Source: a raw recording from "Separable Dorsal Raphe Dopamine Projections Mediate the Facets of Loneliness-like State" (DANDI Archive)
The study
The authors image central amygdala neurons in freely moving DAT-Cre mice and ask how dorsal raphe dopamine input and 24 h of social isolation affect the way these neurons represent social and non-social stimuli.

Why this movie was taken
It is one of many sessions (light on or off, ChrimsonR or tdTomato control, group-housed or isolated), not chosen for what it shows. Male C392 (P137, subordinate rank), group-housed, Day 2, stimulation session: red light on ChrimsonR-expressing dopamine axons in the amygdala. One-photon head-mounted miniature microscope through a GRIN lens; neurons express GCaMP7f (brighter when active). Left: spatially filtered fluorescence. Right: same field, each pixel minus its 25th percentile in the clip, so steady brightness is removed. The outer ring is the lens rim and may flicker with motion; dark halos round active cells come from filtering. Already motion-corrected by the authors; bleaching not corrected. Clip 0 to 59.7 s, 200 frames, each averaging 6 raw frames (about 0.3 s), starting 8.0 min into a 16 min recording, by protocol with a juvenile mouse and an object present. Times of approaches and light pulses are not given; scale not recorded; orientation may be rotated or mirrored.

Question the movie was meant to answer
Which neurons in the field change activity during this minute, when, and do they change together or separately?

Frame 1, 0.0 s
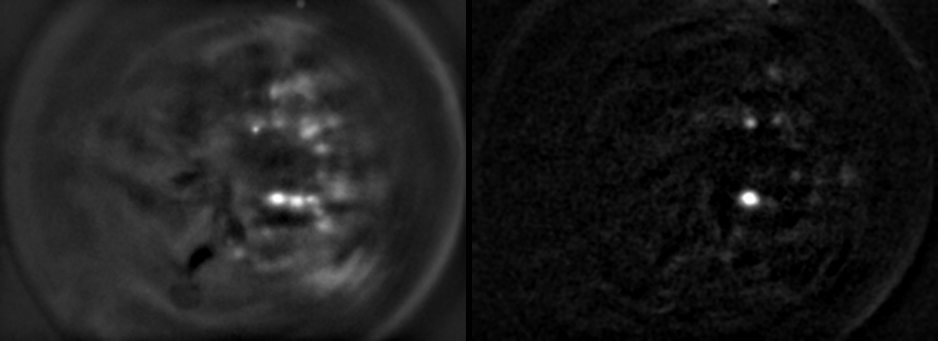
The central amygdala is a mostly GABAergic nucleus whose neurons inhibit one another and send output to brainstem and hypothalamic centres for arousal, defence and approach. Here its neurons carry GCaMP7f, which brightens when spiking lets calcium into the soma, so each flash reports a burst that has been smoothed over a second or more. Dopamine axons from the dorsal raphe also reach this nucleus. In this mouse they carry ChrimsonR, so red light should release dopamine, which acts through slower G-protein-coupled receptors and is expected to bias firing. In slices, the same axons also released glutamate and gave most central amygdala neurons tested a fast excitatory current [PMC4752823], so light could trigger spikes directly as well. The experiment asks how that input shapes responses to a juvenile and an object, though neither the light pulses nor the approaches are marked here.

At the start, activity is sparse. One neuron, at the end of a short row of bright cells, is far above its own low level, so it has probably just fired a burst or is still firing. Across the dark gap from it, a second cell is moderately raised and a neighbour is faintly so. Many other cells glow in the unsubtracted image but nearly vanish after subtraction, so they sit near their baselines. The dark branching gaps are probably blood vessels. One frame cannot show whether the active cells are linked.

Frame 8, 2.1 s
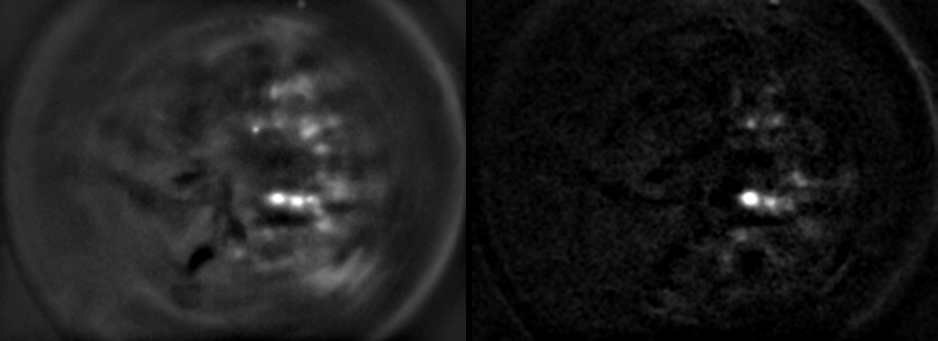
The bright neuron holds its signal for a second and a half, and then it and several others are recruited together. Its signal sags slightly by about 1.5 s and surges again at 1.8 to 2.1 s. GCaMP7f usually fades substantially within a second or so after a brief burst, so sustained or repeated firing fits better than the tail of one burst.

Its next neighbour in the row starts to rise at 1.8 s and jumps at 2.1 s together with the cell beyond it, so the end neuron's own surge is part of the same event. A cell set off from the row had begun a weak rise by 1.2 s and also strengthens, and the tissue across the dark strip brightens faintly. Across the larger gap, the second active cell stays modestly raised while its neighbour climbs to nearly match it by 1.8 s.

These rises fall within about half a second, which suggests a shared excitatory drive or release from inhibition, whether from the stimuli, arousal or the dopamine axons. However, the vessel-like gaps also stand out more at 2.1 s, so shared out-of-focus fluorescence or a small focus shift could contribute.

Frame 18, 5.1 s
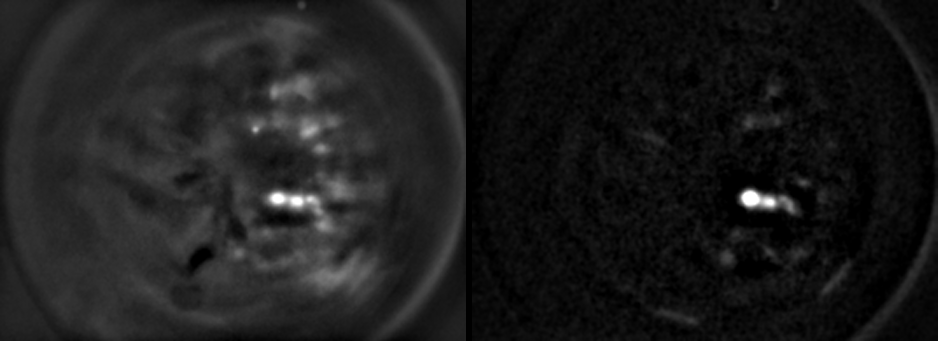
The neurons of the row go from joining in to firing together: the second and third cells climb steeply by 2.7 s, stay high to about 3.6 s, then ease down by 5.1 s. The end neuron surges with them, peaking near 3.6 s before it too begins a slow decline. The rise alone lasts more than a second, so these cells probably kept spiking under a drive that then waned or met growing inhibition. Their closeness means some of the end cell's light may spill into its neighbour, but the third cell's clear rise argues that it was recruited too.

The cell set off from the row is strongest from about 2.1 to 3.3 s and is faint by 5.1 s. Of the pair across the larger gap, one cell simply keeps fading, but its neighbour stays at nearly twice its earlier level until about 4.2 s and then drops, so it probably shared the surge weakly. The shared onset thus gave way to different durations, perhaps from differing inputs or mutual inhibition. The diffuse brightening across the strip fades more slowly. Thin streaks near the lens edge appear with it, so slight tissue movement may contribute there and to the weaker signals.

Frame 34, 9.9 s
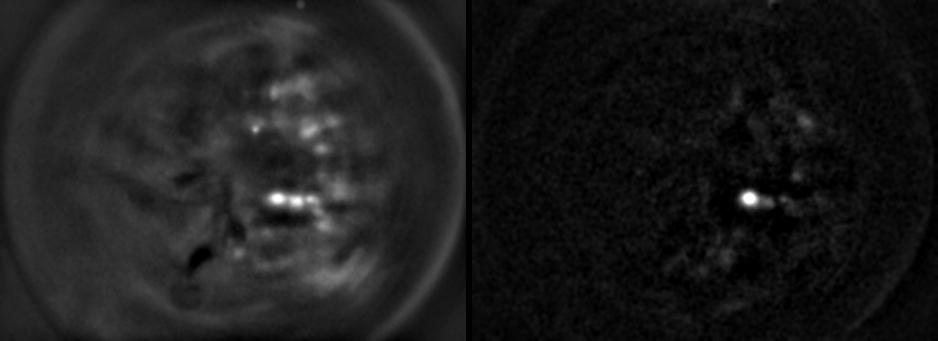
The row's shared activity winds down cell by cell, leaving the end neuron as the main active cell. By 9.9 s it has lost roughly a third of its rise above its low level, a much slower decline than its neighbours', so its firing has probably been sustained or repeated for nearly ten seconds. The second cell falls by half in about three to four seconds, while the third drops sooner and then holds a weak signal. These declines could mean that spiking tapered, but slow calcium clearance in each soma would also stretch them over seconds. Because the end cell remains bright, a focus shift cannot easily explain its neighbours' loss.

The cell set off from the row falls to near background by about 6 s. At 9.9 s a cell across the larger gap brightens, with a weaker spot near the set-off cell, but one frame does not establish a new response. Differing inputs, intrinsic excitability or local inhibition could each produce these unequal durations.

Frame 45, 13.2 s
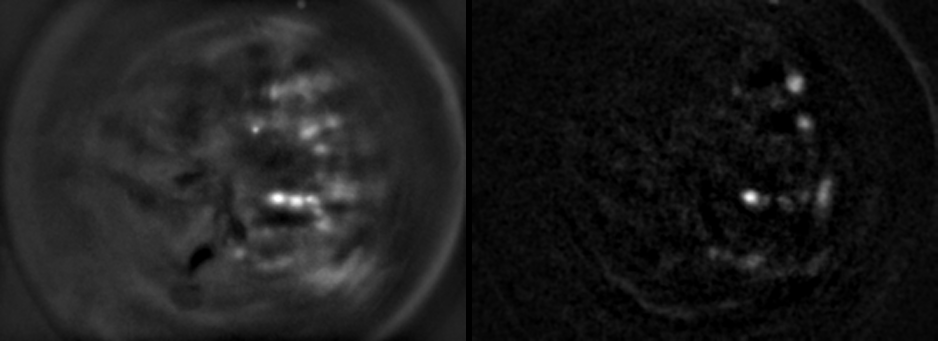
Activity now passes to cells across the larger gap, which fire one after another while the row stays quiet. The faint brightening at 9.9 s was a real onset: that neuron is strong by 10.2 s, peaks at 10.5 s, then falls by half in about 2.4 s. A jump within two or three frames followed by a smooth decay fits one short burst of spikes. A neighbour starts at 10.8 s, about 0.9 s later, and climbs for nearly two seconds to a peak at 12.6 s, so its spikes probably kept arriving. This staggered timing argues against one shared flash of light or a focus shift. It could reflect separate inputs, a common drive reaching cells with different excitability, or release from local inhibition.

Across the dark strip, another cell starts a slow rise at about 11 s and is moderately active by 13.2 s. The row's end neuron weakens gradually but remains active, so its decline overlaps the new responses without showing that they are linked. The weak spot near the set-off cell did not persist. At 13.2 s an elongated signal appears beyond the row; brighter arcs at the lens edge make slight movement a possible cause.

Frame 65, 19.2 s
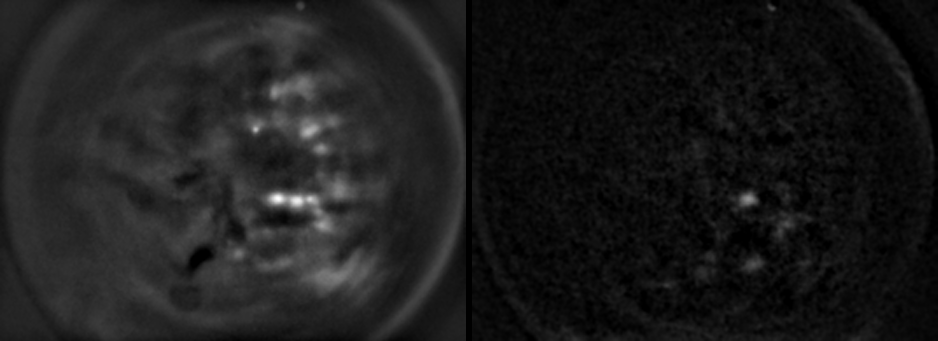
The population quiets over these six seconds, as the cells across the larger gap fade and only one late, weak response joins. The gap pair is nearly at background by about 17 s. Each falls smoothly from its own peak, halving in about two seconds, so their overlapping endings are what calcium clearance after two separate bursts would give. No common stop signal is needed.

The elongated signal beyond the row also fades smoothly, halving in just under two seconds. It outlasts most of the bright arcs seen at 13.2 s, which makes movement a weaker explanation than I suggested and fits decaying calcium, perhaps in an out-of-focus cell or processes.

Across the dark strip, the cell that began to rise near 11 s is strongest near 14.4 s and then declines so slowly that it is still at about 60% of its peak at 19.2 s, so it probably keeps firing. Between it and the elongated signal, a diffuse patch appears by 14.7 s, peaks near 16 s and fades, probably activity in a deeper cell or neuropil. The row's end neuron declines steadily but is still above baseline, so its firing has probably tapered across nearly twenty seconds, independently of these briefer responses.

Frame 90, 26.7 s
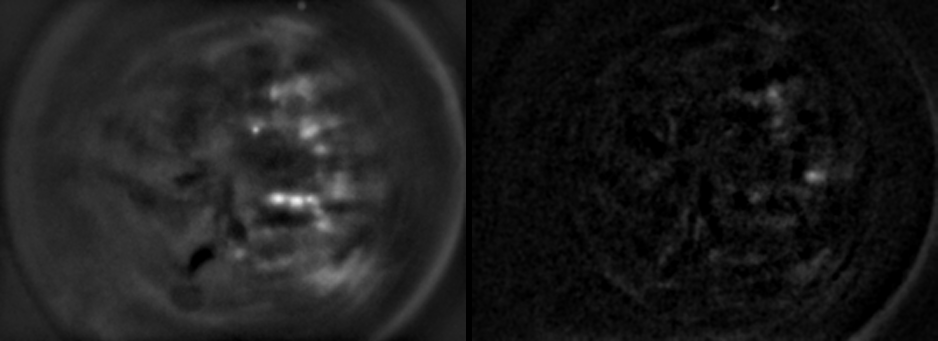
Activity shifts again from the row to cells across the larger gap. The row's end neuron stays moderately active until about 20.4 s, then fades to a weak remnant by 26.7 s, continuing its long taper. Between 21.6 and 22.8 s its signal widens toward the second cell, which was probably weakly reactivated, although spillover from the end cell could contribute.

Meanwhile a neuron at the far edge of the group across the larger gap begins a response at 22.8 s, peaks near 24.0 s and has halved by about 25.5 s, as a weaker signal appears beside it. It is the same cell that fired second in the pair at 10.8 s, but its former leader now stays silent, so it does not need that cell's burst to fire. The rise and fall fit a short burst. The staggered neighbour suggests separate inputs or thresholds more than a shared pulse, and no light-pulse timing is available to test for effects of the dopamine axons.

At 26.7 s a cell beyond the row's other end is bright. Vessel edges and the lens rim sharpen in the same frame, so movement may contribute and this is only a provisional onset.

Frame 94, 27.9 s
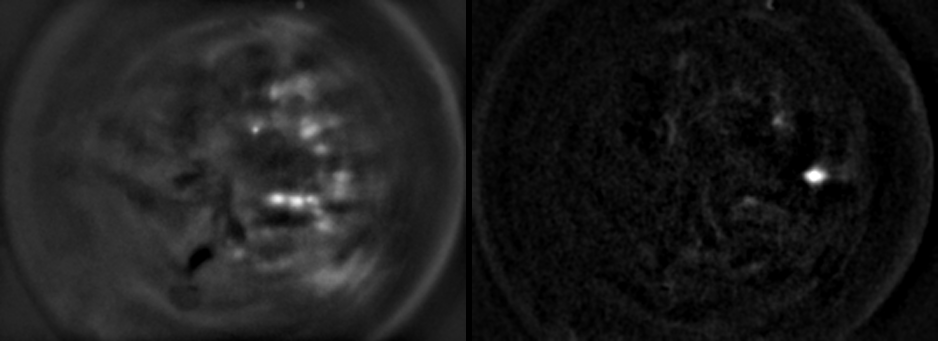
One neuron beyond the row's other end fires strongly, almost alone, which confirms the provisional onset at 26.7 s. Its signal climbs frame after frame through 27.9 s, while the vessel-edge and rim changes largely subside by 27.6 s, so movement cannot account for the rise. GCaMP7f responds to a brief burst within a few tenths of a second, so a climb lasting more than a second probably means that spikes kept arriving and calcium accumulated.

The row stays near baseline, apart from a faint patch at 27.9 s that coincides with renewed rim brightening and may be movement. Across the larger gap, only weak signals remain. This selective recruitment fits an input particular to this cell, or local release from inhibition, better than a field-wide drive. Dopamine could still have biased its excitability. The faint haze beside the soma could be a process, a deeper neighbour or scattered light.

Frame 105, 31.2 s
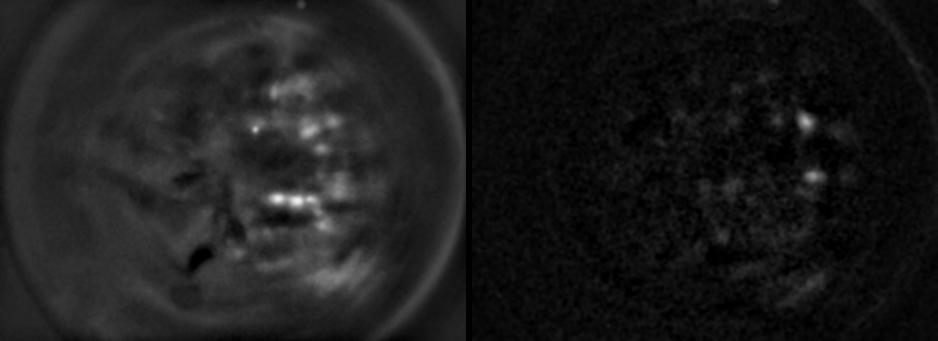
The neuron beyond the row's other end is now past its peak, and a different neuron starts as it declines. Its climb ends by about 28.5 s, then its signal falls smoothly to well below peak at 31.2 s without reaching baseline, halving in about 2.7 s. That is close to the decays of the pair across the larger gap earlier, so it may simply be calcium clearing after a burst; tapering firing could add to it.

By 31.2 s a cell at the edge of the group across the larger gap is clearly bright, having been near background at 30.6 s. It is the same neuron that fired first at 9.9 s, again with a jump over two or three frames. It also brightens in the unsubtracted image, while the lens rim is quieter, so a burst onset is more likely than movement. Its dim neighbour does not rise with it, which favours cell-specific input or differing thresholds over a shared pulse.

Around the row, diffuse brightening from about 29.4 s could be neuropil or out-of-focus activity, but its edges follow the vessels at 30.0 s, so movement may contribute. The row's somata do not fire clearly.

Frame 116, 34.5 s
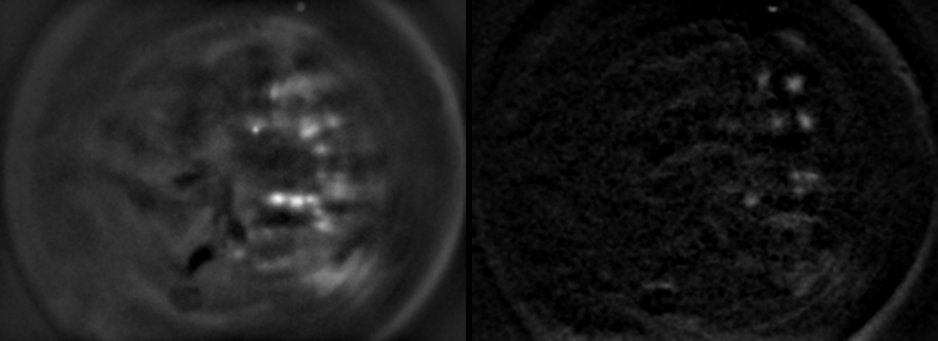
Firing spreads into a staggered cluster of responses, the broadest recruitment since the row's early surge. The onset at 31.2 s was real: that edge cell across the larger gap peaks near 31.8 s, then declines gradually. The partner that followed it at 10.8 s follows it again, starting at 32.1 s, about 0.9 s behind as before, and peaking near 33.6 s. An elongated signal beyond it, strongest near 33 s, could be a deeper cell or processes.

The row's end neuron, quiet at 32.4 s, fires again abruptly by 33.0 s and then fades, without clearly recruiting its row neighbours as it did before. The neuron beyond the row's other end keeps dimming, while two small adjacent signals emerge by 32.4 s and persist. One is the cell set off from the row, which also rose with the end neuron in the early surge.

These onsets, spread over nearly two seconds, could reflect one slow drive, such as arousal, a stimulus or dopamine, reaching cells with different thresholds, or separate inputs. The repeated order of the gap pair hints at a fixed delay or threshold difference, but two repeats could be chance. Movement arcs at 34.5 s make another spot in the group across the gap provisional.

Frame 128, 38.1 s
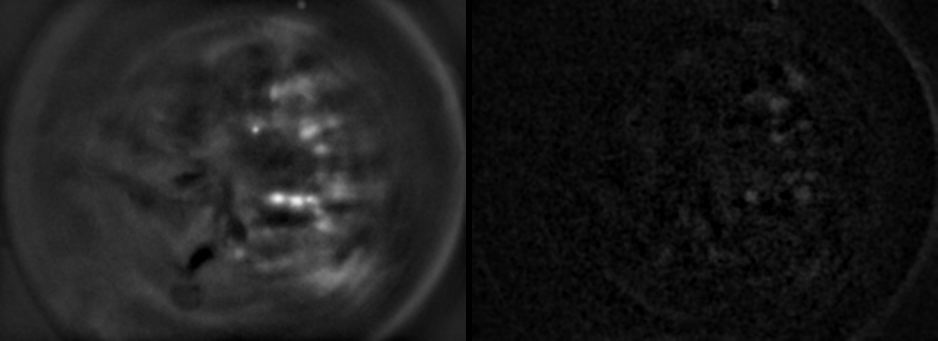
The clustered responses are now winding down, and the population returns to near its quietest state. At 34.5 s four separate cells across the larger gap are raised. They stay visible at 35.1 to 35.7 s as the movement arcs subside, so the group's activity there was largely neuronal. They then fade at unequal rates: two are weak by about 36 s, while two remain detectable past 37 s. The two brightest halve over about 2.4 and 1.5 s, much as the same cells did after their bursts at 10 to 13 s. A decay that repeats in each cell points to its own calcium clearance more than to spiking that tapers under a waning shared drive.

The row's end neuron holds a modest signal until about 36.9 s before weakening, and the paired signals beyond the row's other end are faint by about 37 s. A cell beside the vessel-like gap brightens at 36.0 to 36.3 s and is nearly gone by 37.5 s, which fits a small, brief burst outside the cluster. At 38.1 s faint patches appear across the larger gap and near the row's other end, but renewed rim brightening leaves them provisional.

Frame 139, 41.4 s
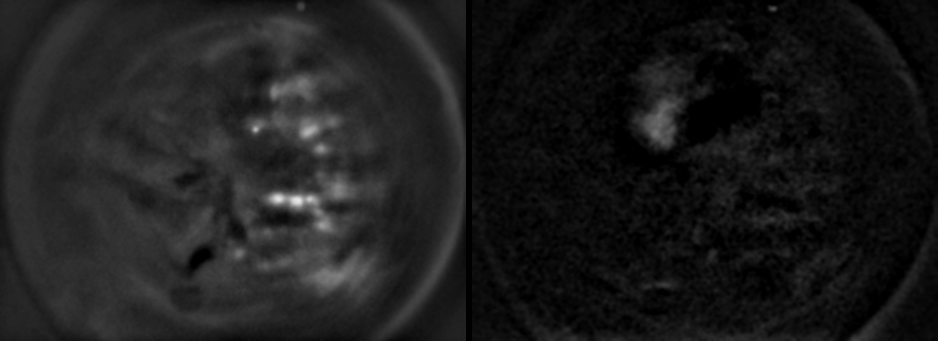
The recorded neurons fall to the quietest state yet: by 39.6 to 40.2 s almost every cell sits near its baseline. Of the faint patches at 38.1 s, one across the larger gap sharpens into a compact spot at 38.4 s and then fades within about a second, which fits a small, brief burst. The others only fade, and one at an end of the row lingers weakly until about 39.6 s, probably residual calcium after the earlier cluster. The drive behind that cluster had probably ended, or local inhibition was holding the cells down. Low fluorescence cannot tell these apart, or exclude sparse spiking. Streaks beneath the row at 40.8 s come with rim brightening, so they are probably movement.

From 41.1 s, and fully by 41.4 s, a bright patch several cell bodies wide appears abruptly beside an equally large dark one. The neurons' resting pattern stays in place and none fires clearly, so this is unlikely to be a somatic burst. Something out of focus crossing the light path, with the filter adding opposite-signed flanks, is more likely; a local tissue or blood-volume change is possible.

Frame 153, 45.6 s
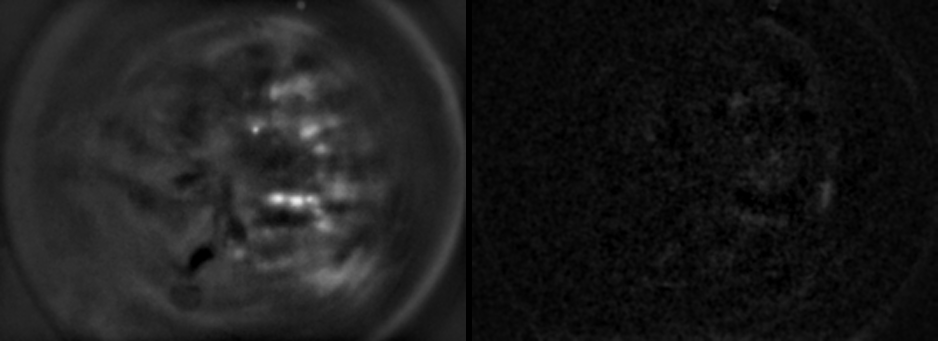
Most of the neurons stay quiet, with only a few weak responses. The row's somata sit at or below their low baseline from about 44 s, so they are probably firing little, although bleaching may add to the dip. In the group across the larger gap, one cell is weakly raised from 43.5 to 45.0 s and another only at 45.0 s, too faint and brief to count as clear bursts.

Near the lens edge beyond the row, an elongated signal appears with movement at 42.9 s but is strongest at 43.2 to 43.5 s, as most of that movement passes, then halves by about 45 s and is still visible at 45.6 s. It is the same source that brightened at 13.2 s, with the same abrupt rise and a similar decay. That repetition fits calcium clearing from one active cell or its processes, probably stretched by the lens edge.

The large bright and dark patches hold nearly the same shape until 45.0 s, then vanish together by 45.3 s. Such a step-like course lacks GCaMP decay and weakens a blood-volume explanation. An object shifting in the light path is likelier; a light-pulse artefact is possible but would probably not be confined to one region.

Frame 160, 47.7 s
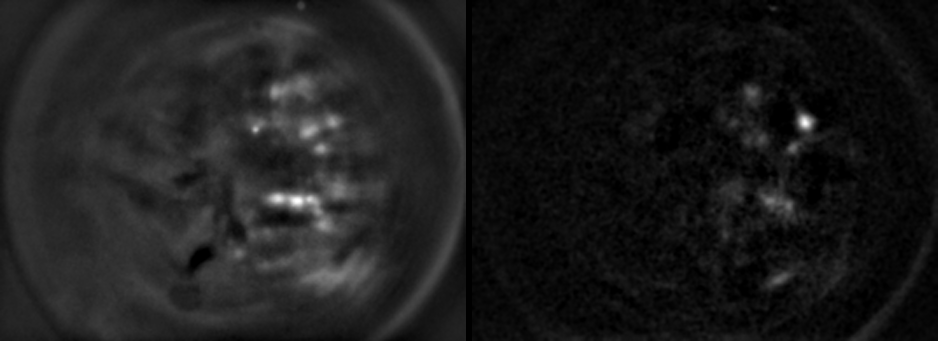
The quiet period ends when one neuron at the edge of the group across the larger gap fires strongly, and about a second later several cells start together. The leader is near background at 45.9 s, clearly raised by 46.2 s and intense from 46.5 s, easing only slightly by 47.7 s. It is the same neuron that fired first at 9.9 and 31.2 s. The compact soma also brightens in the unsubtracted image, so a burst with continued spiking is likely; rim brightening at 46.8 to 47.1 s comes after the onset and cannot explain it.

Its neighbours stay near baseline for about a second, favouring input to this cell or a lower threshold. Then, between 47.4 and 47.7 s, several cells of its group, the middle and third cells of the row and an elongated source near the lens edge all begin to rise within a frame or two of one another. The field is nearly still, and the leader is not rising, so movement or a light change is unlikely. Such a tight onset in cells far apart suggests a fast shared input or release from inhibition more than a slowly spreading drive. The dopamine axons, which can also release glutamate, are one possible source, but no pulse time is given.

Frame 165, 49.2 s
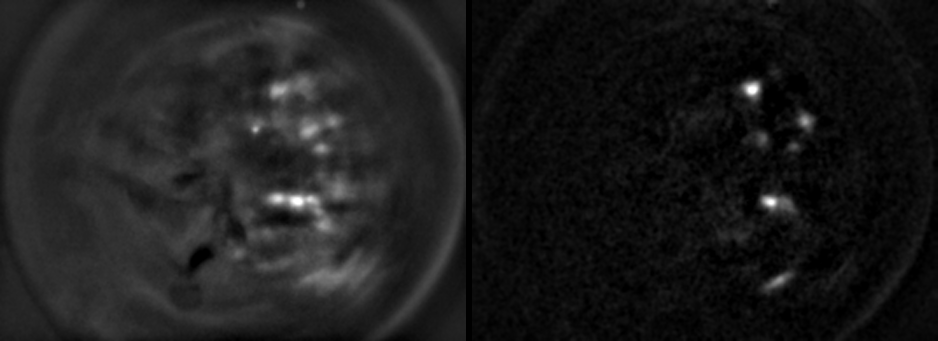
The broader rise at 47.7 s was a real recruitment: several neurons in both groups are now active together, the widest co-activation so far. The weak haze along the row resolves by 48.3 s into strong firing of its middle cell. The adjacent third cell is about half as bright but peaks at 48.0 s, before the middle cell does at 48.6 s, so it is active itself, even if some light spills over. These two also surged together at 2.1 s, but this time the end neuron stays silent. Across the larger gap, one cell climbs for nearly two seconds, already high by 48.9 s, so its spikes probably kept arriving. A second cell peaks near 48.0 s and then eases, and a small neighbour stays weakly raised.

The edge cell that fired first declines steadily as these rise, so no single light or focus change can explain all the signals. The near-simultaneous start with unequal durations fits one shared input whose effect is then shaped by each cell's excitability and local inhibition. The elongated signal near the lens edge peaks at 48.3 s and fades gradually despite little rim change, which favours calcium in a cell or its processes.

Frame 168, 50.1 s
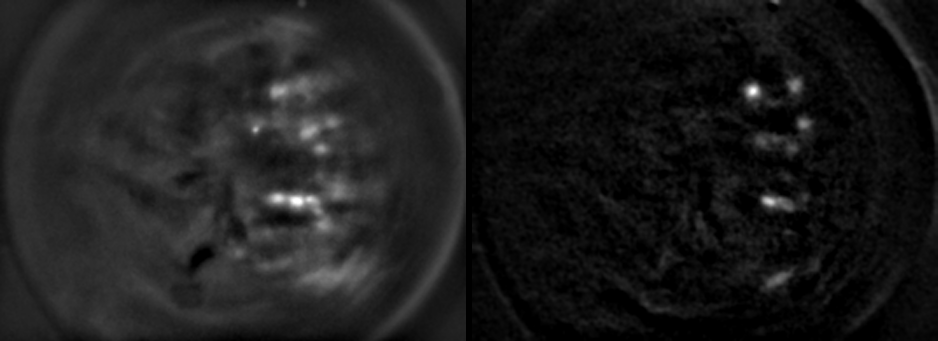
The co-active neurons start to wind down at unequal rates while one further cell probably joins. Across the larger gap, the neuron that had climbed to a high level stays the brightest and eases only slightly, so its firing is probably still sustained. Its weaker companions dim a little. Beside it, a compact soma that was near background at 49.2 s is raised by 49.8 s and clearer at 50.1 s. It is the follower of the leading edge cell at 10.8 and 32.1 s, now more than three seconds behind it instead of about one, so no fixed delay links the pair. Rim and vessel edges brighten over the same interval, so movement could contribute. Yet its neighbours do not rise with it, which favours a late burst from separate input or a higher threshold.

The row's middle cell loses brightness steadily while its dimmer neighbour holds nearly steady, a further sign that this neighbour is active itself. The elongated signal near the lens edge fades slowly, consistent with calcium clearing. A faint bridge between two weak cells across the gap appears with the movement and remains provisional.

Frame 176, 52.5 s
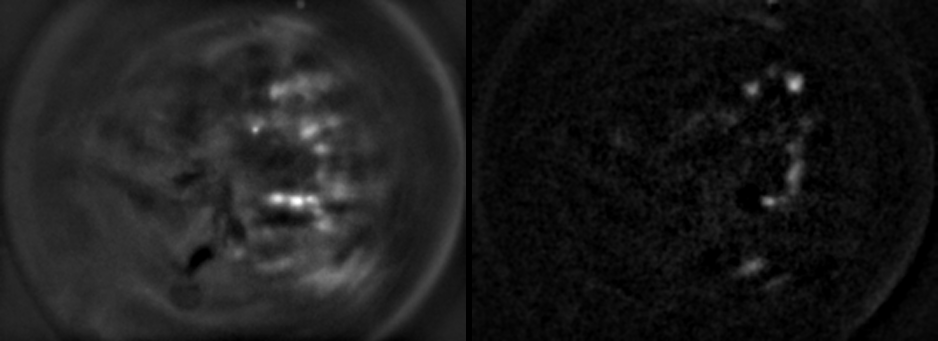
Activity passes between cells as the broad co-activation breaks up. The late joiner across the larger gap was real: it climbs steeply until about 51.3 s, becomes the brightest cell and stays high to about 52 s while the rim quiets, so continued spiking fits better than movement. The neuron that had led the group dims steadily beside it, another companion falls to a faint remnant, and the provisional bridge fades by about 51.3 s.

Along the edge of the gap, a blurred band several cell bodies long emerges near 51.3 s and strengthens until about 52.2 s. Its brightest part lies on the cell set off from the row, which was active in the two earlier clusters, so that cell has probably fired again, with neuropil or out-of-focus neurons filling in the rest; slow tissue movement remains possible. Across the dark strip near the lens edge, the source that was active from 11 to about 25 s rises again from 50.4 s and persists while the elongated one beside it fades.

Such opposite courses argue against a uniform light effect. Separate inputs, staggered thresholds or mutual inhibition could produce them, though the cells that dim do so at the pace of ordinary calcium clearance, so no active suppression is required.

